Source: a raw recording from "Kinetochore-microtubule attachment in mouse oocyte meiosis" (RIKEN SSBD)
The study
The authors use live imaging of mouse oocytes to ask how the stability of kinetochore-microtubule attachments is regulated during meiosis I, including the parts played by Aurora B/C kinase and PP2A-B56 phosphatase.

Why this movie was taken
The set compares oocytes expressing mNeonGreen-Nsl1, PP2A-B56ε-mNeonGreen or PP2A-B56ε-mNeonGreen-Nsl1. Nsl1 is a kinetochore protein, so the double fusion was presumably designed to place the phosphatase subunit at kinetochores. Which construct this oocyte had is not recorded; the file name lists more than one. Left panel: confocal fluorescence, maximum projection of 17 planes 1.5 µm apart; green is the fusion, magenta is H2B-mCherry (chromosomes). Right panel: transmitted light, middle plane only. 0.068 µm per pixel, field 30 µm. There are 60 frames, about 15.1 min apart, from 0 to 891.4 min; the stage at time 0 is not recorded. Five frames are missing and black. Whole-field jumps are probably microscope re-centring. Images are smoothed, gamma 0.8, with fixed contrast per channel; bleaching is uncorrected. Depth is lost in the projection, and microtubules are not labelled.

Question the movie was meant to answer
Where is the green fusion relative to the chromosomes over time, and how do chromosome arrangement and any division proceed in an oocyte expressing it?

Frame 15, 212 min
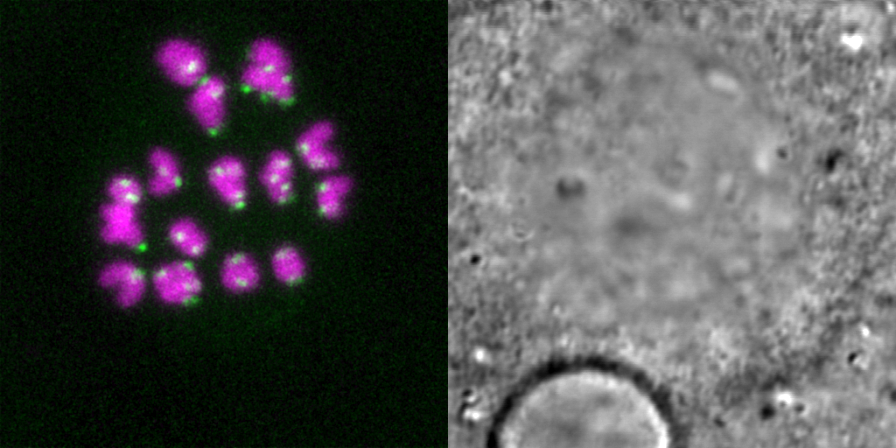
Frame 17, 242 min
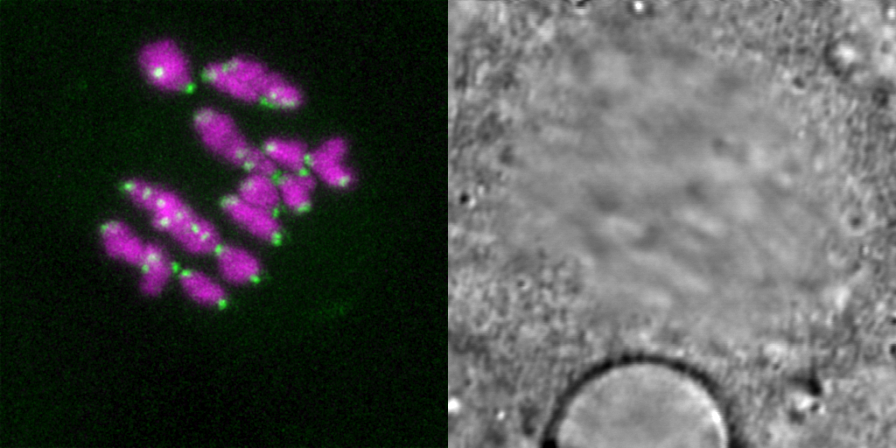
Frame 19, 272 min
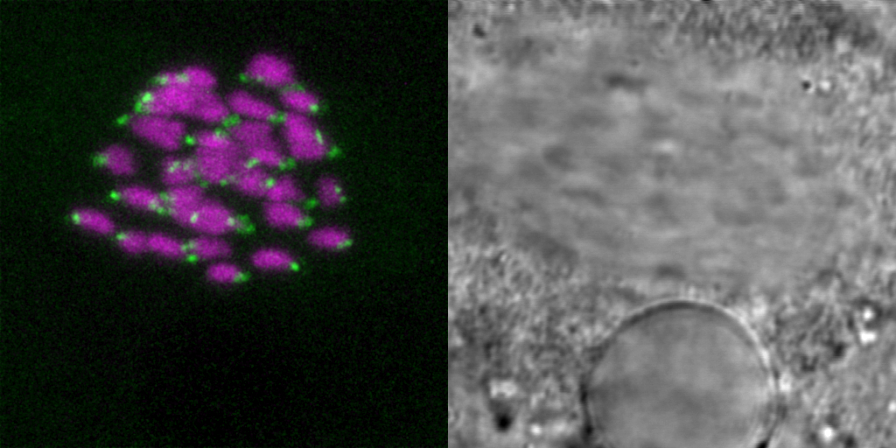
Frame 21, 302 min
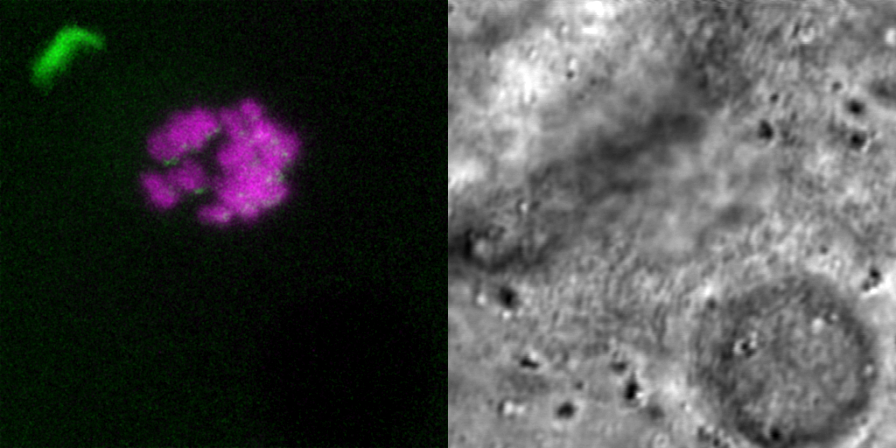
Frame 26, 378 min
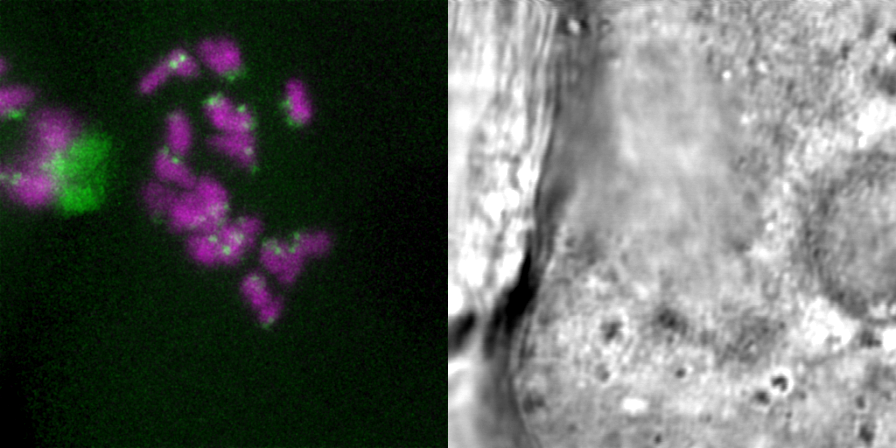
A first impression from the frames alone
Fusion nearly vanishes from kinetochores as a very bright midzone bar appears, then returns before the chromosomes disperse. Seen: crisp dots at 272 min are mostly lost at 302-317 min while a bent midzone bar becomes the brightest fusion structure of the movie; dots return by 347 min, while chromosomes are still clumped. Known: Mis12-complex proteins are usually fairly stable kinetochore components, whereas B56 has been proposed to move from BubR1 to KIF4A at anaphase. Inference: the fusion's position follows B56 binding partners and Cdk1 state more than an Nsl1 anchor. If this is the double fusion, the intended tether is overridden at anaphase.

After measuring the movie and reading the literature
Green tag dims at kinetochores, brightens at midzone
In all four mouse egg cells examined, when the first division begins the green marker at the chromosomes' attachment points dims to less than half, a very bright green band forms between the separating chromosomes, and the attachment points partly regain the marker within about an hour and a half.

The test that would decide the interpretation, an oocyte known to carry Nsl1 alone, is not in this set. What follows separates what was seen from what was not tested.

Seen. At the first meiotic division the green fusion changes place in 4 of 4 oocytes. In L27 dots mark kinetochores until 272 min; at 287 min, a frame absent from the first reader's sheet, the homologues have separated beside a speckled green disc, which becomes a compact bright bar by 302 min. The one 5 min movie, L6, shows speckles midway between the separating sets and then a solid bar within about 10 min, while dots dim. Dot contrast in L27 falls to 0.26 of metaphase at 317 min and is back to 0.56 at 362 min.

'Nearly vanish' is too strong for L27: 35-42 peaks stay above noise and total green/H2B falls only to 0.59. The bright bar is genuine midzone signal but saturates the display.

Could the projection make it? Not alone. Full-strength dots placed into the same compact DNA masks would keep about 0.74-1.04 of their contrast; the observed values are 0.23-0.60, outside the simulated range in 12 of 12 frames from 3 movies. Packing still deepens the dip. Clipping and excerpting make the stills look more extreme.

Against my earlier reading: I had taken the larger number of residual dots in three oocytes as a sign that Nsl1 holds a fraction. Matched for noise, the counts at the deepest frames agree (2.6-4.5 against 3-5 in L13). That comparison is withdrawn. Puncta/H2B minima still differ (0.31-0.45 against 0.19), but with one dim oocyte this is undecided. In L6 dots also fade again after about 500 min.

Inferred. L27, L25 and L6 have many early meiosis I dots (25-38, noise matched) and L13 few (7-12), so L13 may be B56ε alone, whose progressive recruitment the abstract describes, and the others may carry Nsl1. Late expression in L13 is an alternative. The midzone suits B56: the nearest paper opened shows B56 at the central spindle of worm meiosis I, and human B56 works there with KIF4A (cited). Prc1 makes a similar kinetochore-to-midzone change in mouse oocytes, so a kinetochore-linked route without B56 is possible.

Untested: construct, Cdk1 control, KIF4A, transfer of molecules versus filling from cytoplasm, and whether a tether is overridden. The source paper's text and Figure S5E could not be read. This is a reproducible, probably ordinary B56 itinerary in a new setting. Its practical caution, that a kinetochore-targeted phosphatase may not stay put after anaphase onset, holds only if L27 is the double fusion.

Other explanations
1. Compaction or projection blur alone: about 0.03. Simulation fails in 12 of 12 frames; it does add to the dip.
2. Separate pools (cytoplasmic fusion fills the midzone while kinetochores lose theirs): about 0.5 within the best explanation. For: the L13 bar dwarfs its faint kinetochore signal. Untested.
3. Nsl1 behaviour (these oocytes are mNeonGreen-Nsl1, or a kinetochore-linked carrier takes it): about 0.2. For: no known Nsl1-only control; the file name lists mNeonGreen-Nsl1; Prc1 sits with Ndc80 at kinetochores and reaches the midzone in mouse anaphase I; the early dots of 3 movies suit Nsl1. Against: no Mis12-complex midzone report found; L13 lacks strong early dots yet has the bar.
4. Overexpression or tag clustering on antiparallel microtubules: about 0.15, may overlap with the above. Untested.
5. Bleaching or focus: under 0.05; H2B is retained and green recovers.

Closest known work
Nearest opened: PMC7787666. C. elegans oocytes: B56 subunits and PP2A scaffold reach the central spindle in anaphase I through BUB-1's LxxIxE motif. Same: meiosis I, B56, midzone. Differs: worm, native subunits, mainly midbivalent source, no Nsl1. Left as new: the localisation in mouse oocytes, with partial kinetochore loss and return, and possibly in a Nsl1 fusion.
PMC4274259 (Bastos 2014; tried, not open), known through PMC7108865 and PMC7041678 (both opened at passages): PP2A-B56 with KIF4A at the human anaphase central spindle; mitosis, no tether.
PMC7253481 (opened at passages): mouse oocyte Prc1, kinetochores then anaphase I midzone; different protein.
PMC4703885 (opened at passages): Cdk1 promotes B56 binding to BubR1 and RepoMan, RepoMan switch reversed at anaphase; mitosis.
PMC6398977, PMC7072534, PMC13336412: opened at passages; no B56 or MIS12 midzone passage returned.

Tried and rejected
- Residual-dot comparison as evidence of a leaky tether: rejected after noise matching.
- Automatic midzone exclusion failed in L13 frames 28-34 (dot height up to 5.67); replaced by manual boxes. A check masks included midzone at frame 20 and were not used for kinetochore values.
- Midzone totals: saturated and out of field, not interpreted.
- Per-set normalisation assumes half the chromosomes: H2B per set 0.78-1.00 in L27, but 0.60-0.68 in L25 frames 21-23 and 0.35 in L13 frame 28 (undersegmented), so H2B ratios are also given.
- Simulation limits: random placement, unsplit dots, idealised haze, not run on L13. L6 simulation exceeds 1 because its metaphase dots overlap.
- Frames 26-27 of L27 include polar-body chromosomes.
- A mistyped id gave an unrelated paper.
- Nsl1-only test: cannot be run.

